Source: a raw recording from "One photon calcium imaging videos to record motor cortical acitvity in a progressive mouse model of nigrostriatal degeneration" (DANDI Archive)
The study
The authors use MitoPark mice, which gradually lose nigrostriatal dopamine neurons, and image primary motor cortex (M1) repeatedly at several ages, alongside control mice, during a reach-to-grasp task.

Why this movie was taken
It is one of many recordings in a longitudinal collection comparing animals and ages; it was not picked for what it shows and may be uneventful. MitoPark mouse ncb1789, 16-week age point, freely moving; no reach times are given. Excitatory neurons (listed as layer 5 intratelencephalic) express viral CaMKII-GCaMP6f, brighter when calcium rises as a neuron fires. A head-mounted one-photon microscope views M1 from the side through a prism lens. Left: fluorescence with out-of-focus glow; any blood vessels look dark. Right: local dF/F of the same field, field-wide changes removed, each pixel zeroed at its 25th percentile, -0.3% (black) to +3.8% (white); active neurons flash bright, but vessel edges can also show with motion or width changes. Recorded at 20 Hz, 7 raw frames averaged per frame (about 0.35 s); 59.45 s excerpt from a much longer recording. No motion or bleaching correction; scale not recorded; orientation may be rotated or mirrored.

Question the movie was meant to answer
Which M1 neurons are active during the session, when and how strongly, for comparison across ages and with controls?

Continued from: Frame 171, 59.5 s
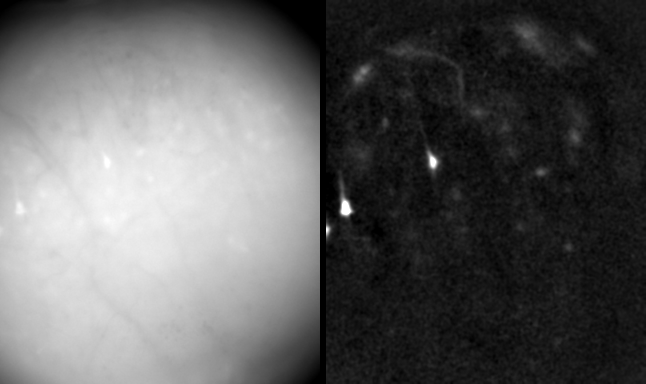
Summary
Excitatory neurons in M1 fire sparsely, and the active set changes within seconds, yet some groups keep returning. Spiking lets in calcium, which brightens GCaMP6f, while synaptic input and each cell's excitability probably set who fires and for how long. At 0.0 s about a dozen sources are active. A neighbouring pair, a nearby cell and a distant elongated source fire together at 0–5 s, and most return near 9 and 32 s; the pair is active again near 54 s. A partly different set, including one cell of the pair, fires near 20.6, 24.8 and 27.3 s. By 11.5 s one tapered neuron dominates. It pauses at 12.6 s, peaks near 15.7 s, is dimmer at 19.2 s and is gone by 23.1 s. From 36.0 to 40.6 s a strong set forms, several members showing probable apical dendrites, then weaker cells join. A local cluster follows. Its central cell is clipped from about 39.5 to 46 s, is probably already declining from about 43.5 s, and has largely wound down by 50.0 s as another set starts. Two cells fire together at 56.0–56.3 s. Two others take over by 58.8 s and remain bright at 59.5 s. One of these occupies the position of the 11.5–19.2 s neuron, so it is probably the same cell firing again.

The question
Partly answered. Individual neurons and onset times are clear, best at 11.5–19.2 s, 39.2–44.8 s and 56.0–59.5 s, where strong cells also show in raw fluorescence. Recurrence at fixed positions is clear too, because the tissue shifts by less than a pixel throughout. Strength is only ranked: bright cells saturate the dF/F display, the brightest clips in raw fluorescence as well, and dF/F does not count spikes. Weak signals during vessel-edge contrast, as at 49.7, 50.7 and 56.7 s, are uncertain, and soft upper patches may mix several cells. The movie cannot link firing to reaching or show an effect of age or dopamine loss; that needs behaviour times, matched cells and many controls.

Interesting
1. Some neurons stay active for 7–12 s (about 11–21 and 38–50 s) while neighbours switch within a second or two. This could reflect persistent input or intrinsic excitability. It is not evidence of dopamine loss: clips from two control mice at the same age also contain spells of about 14 s. Long activity: confident; cause: unknown. Test: compare event durations across ages and controls over full sessions, record electrically, and manipulate dopamine receptors.

2. Probable apical dendrites fade before their somata (16–18, 39.5–40.6, 44.8–46.2 s). The process is lost or halved while the soma is little changed or still clipped at 40.2 and 45.1 s, so the clipped dF/F display alone is not the reason. Dendritic calcium may clear faster, as reported for layer 5 neurons in visual cortex (PMC6974354), or bursts may give way to somatic spiking. Moderately confident of the order; weak dendritic signal could still exaggerate it. Test: two-photon imaging of soma and dendrite with electrical recording.

3. Separated cells fire together repeatedly with changing membership. Six such cells follow one another far better than when their traces are shifted in time (mean correlation 0.44, against at most 0.26 by chance), and the pair and the distant elongated source reach 0.80. The tissue was almost still in the 24.8 s round. Confident in recurrence, moderately in shared input; the six were chosen because they looked co-active, so a blind test is needed. Test: motion-correct the full recording, find groups in one half and check them in the other, and align them to tracked behaviour.

